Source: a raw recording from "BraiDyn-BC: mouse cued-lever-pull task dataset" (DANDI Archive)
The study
The collection links cortex-wide calcium activity to movement and behavioural change in mice over 15 training sessions. Water-restricted, head-fixed mice learn to pull a lever with the right forelimb within 1 s of a tone and hold it for water.

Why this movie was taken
It is a 59.4 s excerpt of one routine session, not chosen for its content: training day 6, female VG1-GC#66 (VGluT1-Cre::Ai162, 141 days old), awake. Excitatory neurons express GCaMP6s, imaged through the intact skull; signals are population activity, not single cells. Olfactory bulbs top, visual cortex bottom, left hemisphere left. Left panel: blue-excited fluorescence, fixed contrast. Right panel: blue minus violet dF/F against each pixel's 25th percentile in this clip, black -4.7% to white +32.6%; some blood-flow signal remains on vessels. Frames average 9 raw frames, about 0.3 s apart; spatial scale not recorded. Tones (0.2 s) without a timely pull: 3.9, 8.5, 13.1, 17.7, 22.4, 27.2, 31.8, 38.4, 43.0, 47.7, 51.8 s; tone with successful pull: 56.4 s; water: 57.0 s. Lever pulls: 33.8, 34.6, 56.6-57.4 s. Lick contacts: 15.6, 56.7 s. Load-sensor movement (session average 1): 1.0 at 34-36 s, 0.6 at 38-40 s, 1.5 at 56-58 s, 0.9 at 58-60 s, otherwise 0.1-0.5.

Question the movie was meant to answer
Where and when does dorsal cortical activity change, and how does it relate to tones, pulls, licks, water and body movement?

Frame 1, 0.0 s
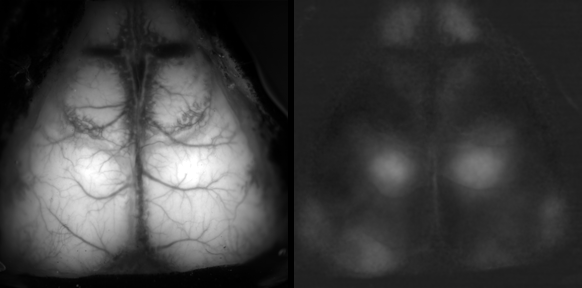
The dorsal cortex of an awake mouse is seen here through intact skull, with both hemispheres meeting at the midline sinus and the olfactory bulbs in front. Excitatory neurons carry GCaMP6s, which brightens when spiking lets calcium in. Each pixel pools many cells and their processes, and the sensor's slow decay blurs activity over roughly a second. Frontal motor areas help drive forelimb action, parietal somatosensory areas receive touch and posture signals, and visual cortex lies at the back; callosal connections and shared arousal often keep the hemispheres in step. The session asks how these areas engage when a tone calls for a right-forelimb pull, whose motor and sensory control is mainly in the left hemisphere, and when water follows.

No tone has sounded yet and body movement is low, but the cortex is not silent. Two nearly mirror-image medial parietal patches, probably hindlimb or trunk somatosensory cortex, stand well above their own low level, while most frontal cortex stays near it. Small postural adjustments or spontaneous bilateral activity could explain this, possibly begun before the clip. Both olfactory bulbs are moderately raised, perhaps with sniffing, and left posterior visual cortex is weakly active. The faint midline streak follows the sinus, so it is probably residual blood signal.

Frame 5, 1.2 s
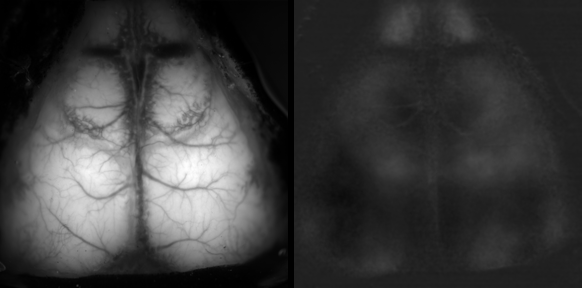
The paired parietal populations are falling quiet: both hindlimb/trunk patches fade almost to their surroundings within about 0.9 s, the left dropping sooner than the right. That pace fits GCaMP6s decay after spiking has largely stopped, so the activity probably reflected a brief event that began before the clip, not a sustained state. With no tone, pull or lick yet and low body movement, the cause remains unknown; a small postural shift or a spontaneous bilateral event would both fit.

Visual cortex follows a separate course. Its left posterior patch peaks at about 0.3 s and then wanes, while a weaker right patch emerges, so the two sides are not in step here. Lateral parietal cortex dips, more lastingly on the left, and by 1.2 s a faint, broad rise spans frontolateral cortex on both sides, perhaps a small arousal fluctuation. Faint vessel outlines there warn of some residual blood signal. The olfactory bulbs stay raised throughout, so their drive, possibly sniffing, is independent of the parietal event.

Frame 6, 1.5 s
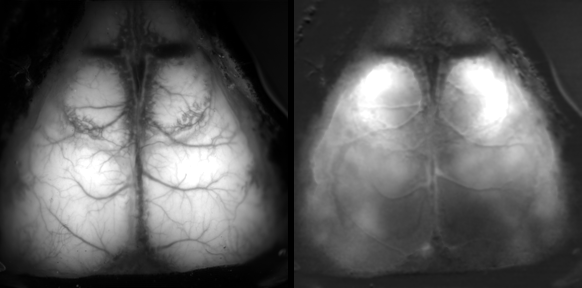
Excitatory neurons in frontal cortex fire in a sudden, massive burst on both sides. Within one 0.3 s step, the anterolateral frontal areas, probably premotor cortex including the region linked to licking, go from barely raised to beyond the top of the dF/F scale. The right focus reaches further back along the lateral edge; medial frontal cortex rises less. Parietal somatosensory and lateral cortex join more weakly, while medial posterior cortex, probably retrosplenial, stays low. The faint frontolateral rise at 1.2 s may have been this event's leading edge.

Such near-simultaneous recruitment suggests shared drive, through callosal or thalamic loops. No tone, lick or pull accompanies it. Load-sensor movement averages only half the session mean here, but the brain shifts slightly, so a small movement such as a facial one is possible; otherwise the burst is spontaneous. Some GCaMP6 transgenic lines show brief, bilateral interictal-like bursts that favour anterolateral cortex [PMC5604087]; the place fits, but without electrical recording this is untested. The olfactory bulbs hold their level, so they do not share the surge. The slight shift or residual blood signal explains the sharp vessel edges, but not the broad frontal foci, since the blue-excited fluorescence itself rises by about a third there.

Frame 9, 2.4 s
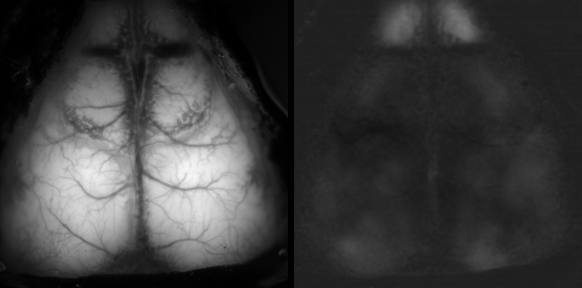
The frontal burst ends almost as abruptly as it began. Both anterolateral foci drop steeply by 1.8 s and are nearly back to their low level by 2.4 s, the right lateral rim fading last. With GCaMP6s's slow decay, so quick a fall implies that spiking stopped soon after the peak, making this one brief synchronous volley rather than sustained motor activity. Medial parietal cortex holds its weaker rise to 1.8 s, when frontal activity is already falling, then fades too. That lag could reflect spread from frontal cortex or sensory feedback from a small movement. The vessel outlines vanish along with the burst, which would fit a brief movement, but an interictal-like discharge remains possible.

As the cortex quietens, the olfactory bulbs brighten from about 2.1 s and become the most active region, probably through renewed sniffing. Posterior visual patches stand out weakly on both sides, the right emerging first. The first tone is still ahead, so none of this is tone-driven.

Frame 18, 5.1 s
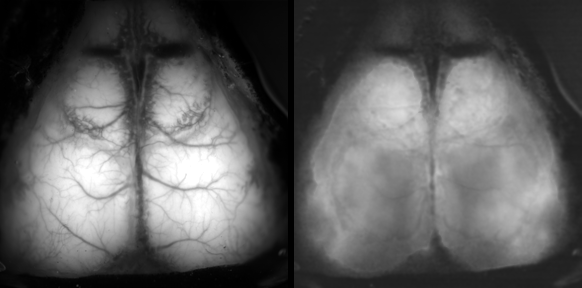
Excitatory activity spreads across nearly the whole dorsal cortex after the first tone, but not at once. At 4.2 s, 0.3 s after tone onset, both hemispheres are still quiet; by 4.8 s frontal motor and lateral parietal areas are up together, and by 5.1 s frontal cortex leads a still-growing rise. Medial parietal cortex lags, and posterior visual cortex joins last. This delay and breadth suit arousal or movement preparation better than a fast auditory relay, but one trial cannot exclude spontaneous coincidence. No pull follows and load-sensor movement stays low, so the rise does not amount to lever action. The vessel outlines suggest some blood or motion signal on top.

Before the tone, frontal and lateral cortex sink below their usual low level at 3.0 s, perhaps post-burst suppression or a delayed blood-volume effect. Retrosplenial and right medial visual cortex are active then, followed at 3.6 s by paired lateral parietal foci and medial frontal cortex. The bulbs fade, most clearly by 4.8 s, as cortex rises.

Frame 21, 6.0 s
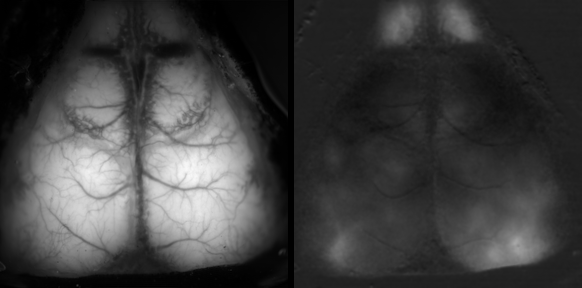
The cortex-wide activation collapses from front to back, so it was a transient lasting about a second rather than a lasting engaged state. Frontal populations drop steeply by 5.4 s and lie below their usual low level by 6.0 s, most clearly on the right. As after the 1.5 s burst, this could be post-burst suppression. However, vessels now stand out dark, so a delayed blood-volume rise probably contributes. The 1 s response window has closed without a pull.

Posterior visual cortex outlasts the rest. Paired lateral foci, probably higher visual areas, emerge as the general rise fades. The left one wanes by 6.0 s while the right spreads medially, so local or visual drive is possible. A left medial parietal patch also lingers, then fades.

The olfactory bulbs rebound from 5.4 s and are bright by 6.0 s. Bulb activity has now risen after both large frontal events, although it dipped only before the second and held steady during the first. This hints at a link with breathing or sniffing state, but two events cannot establish it.

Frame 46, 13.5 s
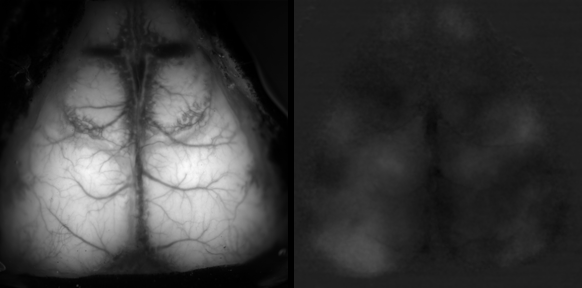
Excitatory populations move from a regional, posterior state into brief events that involve much of the cortex. At 7.2 s anterolateral frontal cortex is moderately active with retrosplenial cortex. Visual cortex on both sides and left medial parietal cortex, probably somatosensory, then build up before the 8.5 s tone and peak at 8.7-9.0 s. At 9.6 s only the left parietal focus stands out. Within one 0.3 s step, at 9.9 s, both hemispheres rise together, and by 10.2 s right lateral visual and posterior parietal cortex reach about 30%. The blue-excited fluorescence brightens too, supporting a real calcium rise. It starts 1.4 s after the tone, later than the 0.9 s seen after the first tone and outside the response window. A slow, variable tone effect through arousal is therefore possible, but no pull follows.

Frontal cortex then sinks deeply by 11.1 s while paired lateral visual foci persist. A second, weaker event at 11.7 s spares medial parietal cortex, and at 12.6 s right visual cortex surges to the top of the scale for about one frame, with a smaller left counterpart. Neither has a tone, pull or lick near it, so cortex also generates such events unprompted. By 13.5 s, 0.4 s after the third tone, most activity has faded.

The bulbs are low from 8.1 s and lowest through the 9.9 s event, again without any simple opposition to frontal cortex.

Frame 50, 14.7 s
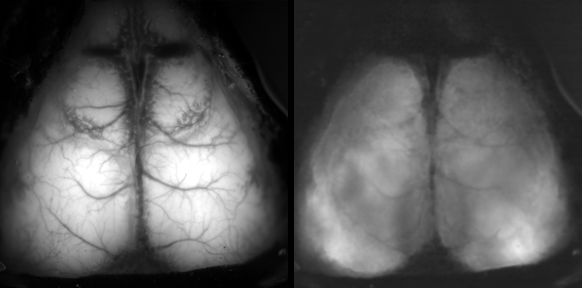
Excitatory populations swing from a widespread low to cortex-wide activation, this time led from the back. At 13.8 and 14.1 s, frontal and right posterior cortex lie below their usual low level, while a left visual patch persists but weakens. By 14.4 s lateral visual areas on both sides lead a general rise, and by 14.7 s frontal and parietal cortex have joined strongly. Posterior visual cortex remains strongest, with left activity running forward along the lateral edge, possibly into auditory cortex. Retrosplenial cortex and a left lateral parietal pocket, perhaps barrel cortex, rise less.

The clear rise comes about 1.3 s after the third tone, close to the 1.4 s delay after the second but later than after the first, when frontal cortex led. Timing and leading area both vary, and similar rises occurred between tones, so a fast, stereotyped tone response is unlikely. A slow arousal response to tones, visual input or a spontaneous wave with shared bilateral drive would each fit. No pull occurs and load-sensor movement is low, although a lick follows at 15.6 s, so preparation for it is possible. The bulbs fade as cortex rises, but this does not restore a reliable opposition.

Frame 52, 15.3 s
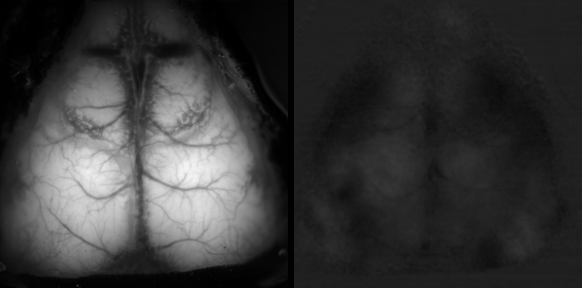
The cortex-wide activation shuts down within about 0.6 s, so this was another brief, synchronous event. Excitatory activity drops everywhere by 15.0 s, first and furthest in anterolateral frontal cortex, while medial frontal, parietal and lateral visual areas hold a weak remainder. By 15.3 s only traces persist in the paired medial parietal areas and right lateral visual cortex. So frontal cortex again quietens ahead of posterior cortex, even though the back led this rise.

Anterolateral frontal cortex on both sides and the left lateral parietal pocket now lie below their usual low level. An undershoot has followed earlier events, which fits a recurring post-burst suppression. The fall is fast for GCaMP6s, however, so incompletely corrected blood volume or motion may steepen it.

The lick at 15.6 s is about to come, yet the probable licking-related frontal area is low. That weakens the idea that the wave was sustained lick preparation, though a brief trigger remains possible. The bulbs barely change.

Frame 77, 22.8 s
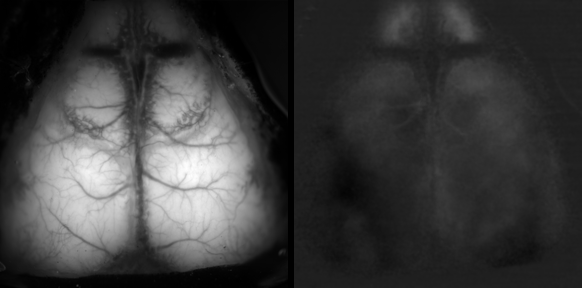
Posterior cortex goes into a deep low after the back-led wave, then activity returns as separate regional patches. At 16.5 s parietal, retrosplenial and visual areas lie at or near the scale floor while anterolateral frontal cortex is spared. The low is deepest where that wave was strongest, fitting post-burst suppression, a delayed blood-volume rise, or both; the 15.6 s lick may contribute. By 17.7 s, as the tone begins, most areas have recovered and visual patches stand out.

Left visual cortex then rises to about 12% at 18.0-18.3 s, 0.3-0.6 s after tone onset, with much less on the right. Because it was already recovering when the tone began, the tone need not be the cause. By 19.2 s paired frontal and lateral parietal areas, perhaps orofacial somatosensory cortex, are active while medial parietal cortex is low, possibly reflecting unmeasured facial movement. A weak, broad rise follows at 19.8-20.1 s, with a second, smaller left visual peak, and frontal activity fades by 20.4 s. At 21.3 s frontal and lateral areas rise again as visual cortex sinks, leaving a retrosplenial strip, stronger on the right, at 21.6 s.

By 22.8 s, 0.4 s after the next tone, frontal cortex is only mildly raised, a rise partly present beforehand, so there is no clear tone response yet. The bulbs peak with the broad rise at 20.1 s and are bright again at 22.5 s, further weakening their opposition.

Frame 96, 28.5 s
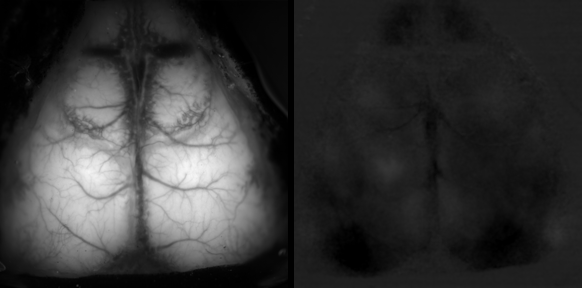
Excitatory populations build up region by region to another brief cortex-wide event, which peaks in visual cortex before the next tone. First, frontolateral cortex on both sides jumps from about 3% to 11-12% at 23.1 s, 0.7 s after the last tone, while visual cortex stays low. This falls inside the response window and could be tone-linked or facial, but no pull follows. By 23.7 s only a weak lateral band from frontal to parietal cortex remains, and by 24.6 s mainly its lateral parietal part, possibly orofacial or whisker somatosensory cortex. By 25.8 s frontal motor areas and paired retrosplenial strips have joined, while medial parietal cortex stays low. Visual cortex starts to surge at 26.4 s, the left slightly ahead, and peaks at 26.7-27.0 s with the right beyond the scale; medial parietal cortex rises least.

The 27.2 s tone cannot have triggered this surge. Visual input, arousal or spontaneous shared drive could explain it; a slight brain shift suggests some movement too, despite low load-sensor readings. An interictal-like volley is less likely, since such events in other GCaMP6 lines are typically absent from visual cortex [PMC5604087]. By 27.6 s only a weak right visual remnant stands out, and at 28.5 s visual cortex is lowest. This again fits suppression or delayed blood volume where activity was strongest. The bulbs fade with the rise but stay low afterward, so their rebound is not consistent.

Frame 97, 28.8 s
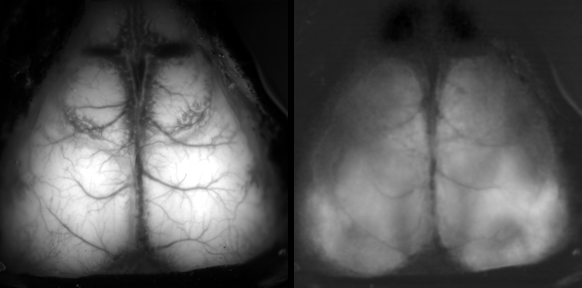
Excitatory populations fire in another cortex-wide event only about 2 s after the 26.7 s surge, going from a general low to strong activation of both hemispheres within one 0.3 s step. The blue-excited fluorescence brightens too, so the correction alone did not create the rise. Posterior cortex dominates: activity is strongest in right lateral visual and posterior parietal areas, with a weaker left counterpart along the lateral edge. Medial frontal and medial parietal cortex join moderately, but anterolateral frontal cortex and the right lateral parietal margin lag.

Within right visual cortex, a pocket that was deeply low at 28.5 s rises less than the tissue around it, and the left shows a fainter version. These neurons may still be suppressed after the last surge, or lingering blood volume may mask their calcium signal.

The jump comes 1.6 s after the 27.2 s tone, after the response window, without a pull or lick and with low load-sensor movement. Shared spontaneous or arousal drive fits better than a fast tone response, though a late effect of the tone on arousal cannot be excluded, because cortex-wide rises also followed the second and third tones by 1.3-1.4 s. An interictal-like volley is less likely for an event this posterior [PMC5604087]. The bulbs stay low.

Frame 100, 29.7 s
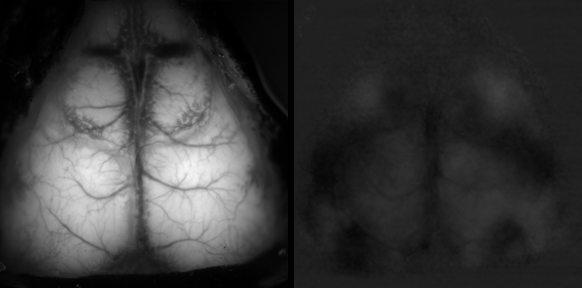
Excitatory activity peaks and then collapses, so this event too lasted only about a second. Posterior populations still climb at 29.1 s, with right lateral visual and posterior parietal cortex approaching 30%, while medial parietal and medial frontal cortex already dim. Most areas then fall steeply to low levels by 29.7 s, too early to involve the 31.8 s tone.

Anterolateral frontal foci, probably premotor, outlast the rest on both sides, the right more strongly. They lagged in the rise and now simply fade more slowly, which breaks the earlier pattern of frontal cortex quietening first. Late orofacial motor activity could explain this, but no lick is recorded.

The pockets within visual cortex stay lower than the tissue around them throughout and end darkest, together with lateral parietal bands. Such persistence suggests a slow process beneath the fast event, either lasting suppression or raised blood volume. The bulbs recover from their low as cortex falls.

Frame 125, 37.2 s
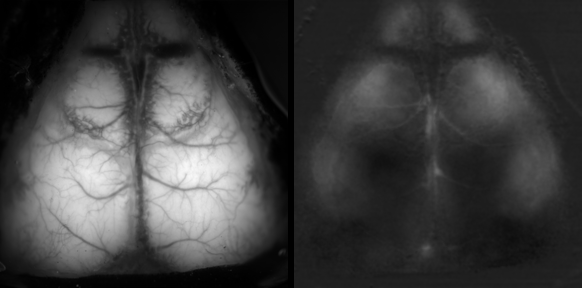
Movement now engages cortex in two steps: a frontal-led, cortex-wide rise at the first pull, then a medial parietal one. At 30.9 s visual cortex is active on both sides; the left pocket that was darkest at 29.7 s has recovered, while a right one remains low. Frontal cortex jumps from 2% to 12-13% in the 0.3 s that begins with the 31.8 s tone and stays up at 32.1 s as visual cortex joins. A tone contribution is possible, but no earlier tone was followed so quickly, so chance is not excluded. By 33.0 s nearly the whole cortex is deeply low.

A late pull at 33.8 s ends that low. Frontal cortex leads a bilateral rise at 33.9 s, with medial parietal and lateral areas close behind. It is modestly stronger in left anterolateral cortex, a bias also present at 5.1 s without a pull, so it does not mark the right forelimb. Frontal activity then fades, while medial parietal patches, probably hindlimb/trunk somatosensory cortex, peak at about 15% by 34.5-34.8 s with greater body movement. The order suggests motor output or arousal first and postural feedback after, and supports a postural explanation for the opening patches. The bulbs brighten strongly, perhaps with sniffing.

Most cortex is low again by 36.0 s; the bright midline vessels suggest a strong blood-flow contribution. By 37.2 s frontal and lateral parietal areas re-engage, possibly through facial movement.

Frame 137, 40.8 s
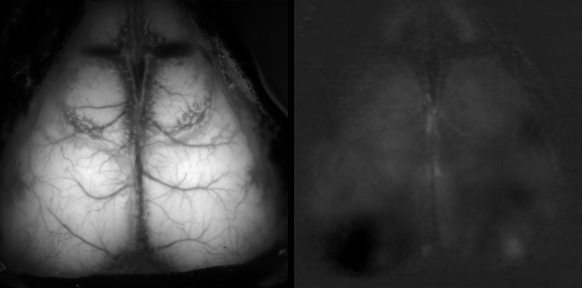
Visual cortex falls steeply on both sides by 37.5-37.8 s as paired retrosplenial strips rise, a split between neighbouring posterior networks. No visual surge was seen just before, and much of the low reverses within 0.6-0.9 s. That weakens post-burst suppression or delayed blood volume as a general explanation; a brief withdrawal of excitatory drive is plausible.

Anterolateral frontal cortex peaks at about 10% on both sides at 38.1 s, before the 38.4 s tone, and is already fading as the tone begins. By 39.0 s a broad rise is led by posterolateral cortex, strongest on the left, possibly including auditory areas. At 39.3-39.6 s visual cortex peaks at nearly 20% and paired medial parietal patches emerge, stronger on the left, while anterolateral frontal cortex stays low. A tone contribution is possible, at a delay like that after the first tone, but frontal cortex led then and does not now. Moderate load-sensor movement at 38-40 s better suits the parietal patches, adding support for postural feedback. No pull follows, and sustained frontal engagement is absent.

The bulbs brighten with this cortical rise, again against strict opposition. By 40.8 s most cortex is quiet, and left visual cortex is deeply low while a weak right focus persists, so the two sides decouple.

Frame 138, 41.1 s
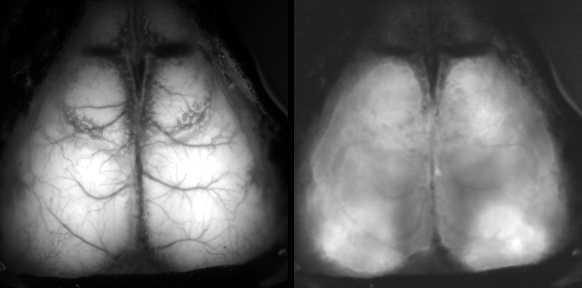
Excitatory neurons across both hemispheres fire in another abrupt, near-synchronous event, taking the cortex from quiet to strong activation within one 0.3 s step. Two poles dominate together: posterior and lateral visual cortex, strongest on the right, and frontal motor areas on both sides. Medial parietal and retrosplenial cortex between them rise less. The blue-excited fluorescence also brightens by about a fifth to a quarter at both poles, supporting a real calcium rise.

Left visual cortex, deeply low at 40.8 s, jumps almost as high as the right. Its neurons could therefore still be recruited strongly, so the preceding low was probably a brief withdrawal of drive rather than lasting inhibition. The shared volley overrides the earlier decoupling of the two sides.

The event comes 2.7 s after the last tone and well before the next, with no pull or lick and low load-sensor movement. Spontaneous or arousal-linked drive remains plausible. An interictal-like volley cannot be ruled out, but those known from other GCaMP6 lines favour anterolateral cortex and are usually weak or absent in visual cortex, which is strongest here [PMC5604087]. The olfactory bulbs do not join in.

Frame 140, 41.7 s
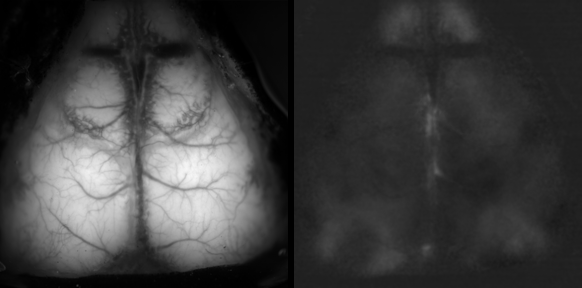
Excitatory populations across both hemispheres fall quiet together, ending this event within about 0.6 s of its peak. By 41.4 s the signal has roughly halved everywhere while keeping its frontal and visual poles, and by 41.7 s most cortex is back near its low level. Frontal and posterior areas decline in parallel, so this event does not repeat the front-first shutdown seen after some others. A shared drive that stops everywhere at once, without sustained firing at either pole, would fit. The blue-excited fluorescence dims too, but so fast a fall for GCaMP6s may include motion or blood signal; the bright midline vessels show some of the latter.

Weak activity lingers in visual cortex on both sides, around a lower pocket on the left, and in right frontal cortex. Right medial parietal cortex is lowest, but no widespread deep undershoot has appeared yet.

Both olfactory bulbs brighten as the cortex falls, possibly through renewed sniffing, as after several earlier events but not all.

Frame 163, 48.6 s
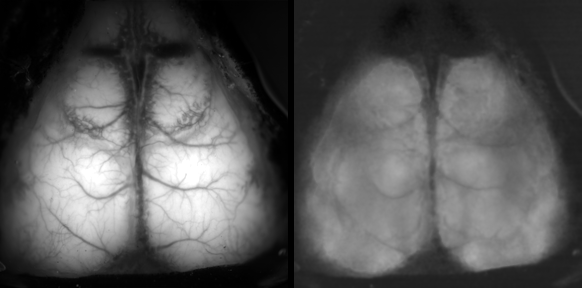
Excitatory activity spreads across nearly the whole dorsal cortex by 48.6 s, 0.9 s after the latest tone, but visual cortex had already surged on both sides to about 17% at 47.4 s, before that tone. The tone therefore did not start the posterior rise, though it may have helped recruit frontal and parietal cortex from 48.3 s. The blue-excited signal also brightens, supporting a real calcium rise. Broad arousal or a spontaneous wave remains plausible; no pull follows and load-sensor movement stays low.

The undershoot missing at 41.7 s arrives at 42.0-42.3 s as a deep low over both hemispheres, including right visual cortex. It tends to be deepest where the 41.1 s event was strong, as post-burst suppression or delayed blood volume would predict. By 42.9 s it lingers only in frontal and left visual cortex, while a left parietal patch is already active. Activity then returns regionally: lateral posterior areas at 44.1 s, right-dominant visual cortex by 44.7-45.0 s, and a left parietal focus, probably limb somatosensory, with frontolateral areas at 45.9-46.2 s, while retrosplenial cortex is low by 46.2 s.

The bulbs, bright at 42.9 s, are deeply low from 44.1 s onward, even while most cortex is only weakly active, so their decline precedes this wave.

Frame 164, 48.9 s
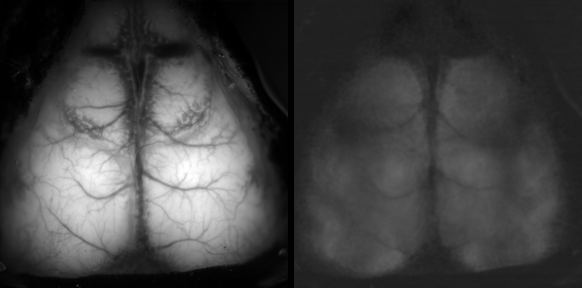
Excitatory populations stop firing together across both hemispheres, so the cortex-wide event is already collapsing 0.3 s after its strong, broad state at 48.6 s. Most areas lose more than half of their rise, and the blue-excited fluorescence dims as well, consistent with loss of a shared drive. A fall this fast is steep for GCaMP6s, so motion or imperfect blood correction may add to it.

The spatial pattern largely survives at lower strength. Frontal cortex, paired medial parietal patches and posterior and lateral visual areas stay modestly raised, while the lateral bands between frontal and parietal cortex, which rose less, come closest to their low level. No area clearly shuts down first, much as after the 41.1 s event.

The response window closed at 48.7 s without a pull, so even if the tone helped recruit frontal cortex, that engagement was brief and led to no lever action. The olfactory bulbs partly recover from their deep low as cortex falls.

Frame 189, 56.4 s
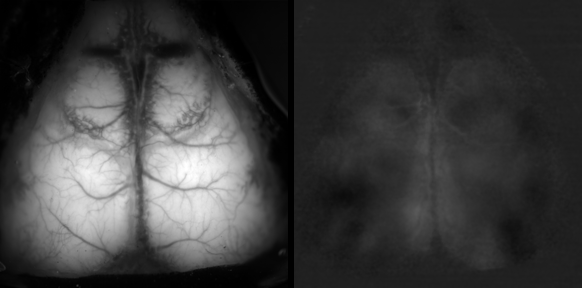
Excitatory activity rebounds at once after the last event, now from the back. At 49.2 s visual cortex on both sides jumps beyond the top of the scale within one 0.3 s step, while anterolateral frontal cortex is near its low level. By 49.5 s the visual surge has halved and frontal cortex rises to about 14%, then outlasts it at 49.8 s. The blue-excited fluorescence rises by over a fifth in visual cortex, so calcium rather than correction drives it. It starts 1.5 s after the 47.7 s tone with no pull; the brain shifts slightly, so visual input, arousal or a small movement could each contribute. By 50.1 s weak frontolateral and right medial parietal patches remain, and by 50.4-51.0 s nearly the whole cortex is deeply low, consistent with suppression plus some delayed blood volume.

The 51.8 s tone is followed by a weak, posterior-led rise peaking at 52.2 s, already starting as the tone sounds, and the bulbs are bright at 52.5 s, probably with sniffing. By 54.0 s lateral parietal areas, perhaps orofacial or whisker cortex, and medial frontal areas dominate, and at 54.9 s frontal cortex briefly reaches 7-9% while visual cortex is low.

At 56.4 s, as the successful trial's tone begins, paired retrosplenial strips lead and frontal cortex is only weakly raised, without a left-sided motor focus. Strong preparation is therefore not evident, although the pull starts just 0.2 s later, so anticipation or a chance-timed pull is possible.

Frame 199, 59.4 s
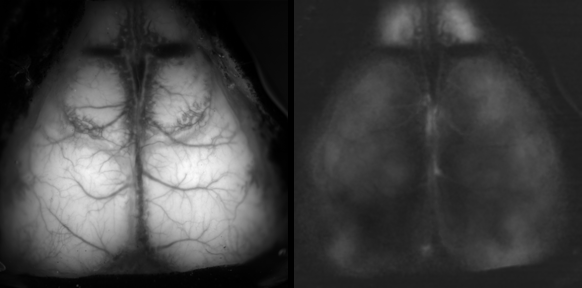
Movement in the successful trial recruits a broad, sustained cortical network. By 57.0 s, after the tone, pull and lick have begun, excitatory activity is high on both sides, strongest in medial parietal and lateral posterior areas, while medial frontal pockets and retrosplenial cortex rise less. It starts too early for water to be the trigger, but tone, pull and lick are too close together to separate.

The parietal patches, probably limb and trunk somatosensory cortex, stay high to 57.9 s as frontal activity fades. With the clip's strongest body movement, this supports sensory feedback from posture and limb. Their near symmetry argues against pure right-forelimb control, though the left outlasts the right modestly at 58.5 s. Lateral visual foci peak late, possibly through arousal or visual motion.

The bulbs brighten from 57.0 s and remain bright at 59.4 s, perhaps with sniffing. By then parietal cortex is quiet and frontolateral areas, especially on the right, re-engage weakly. No lick is recorded after water, so the cause is unclear; bright midline vessels show residual blood signal.

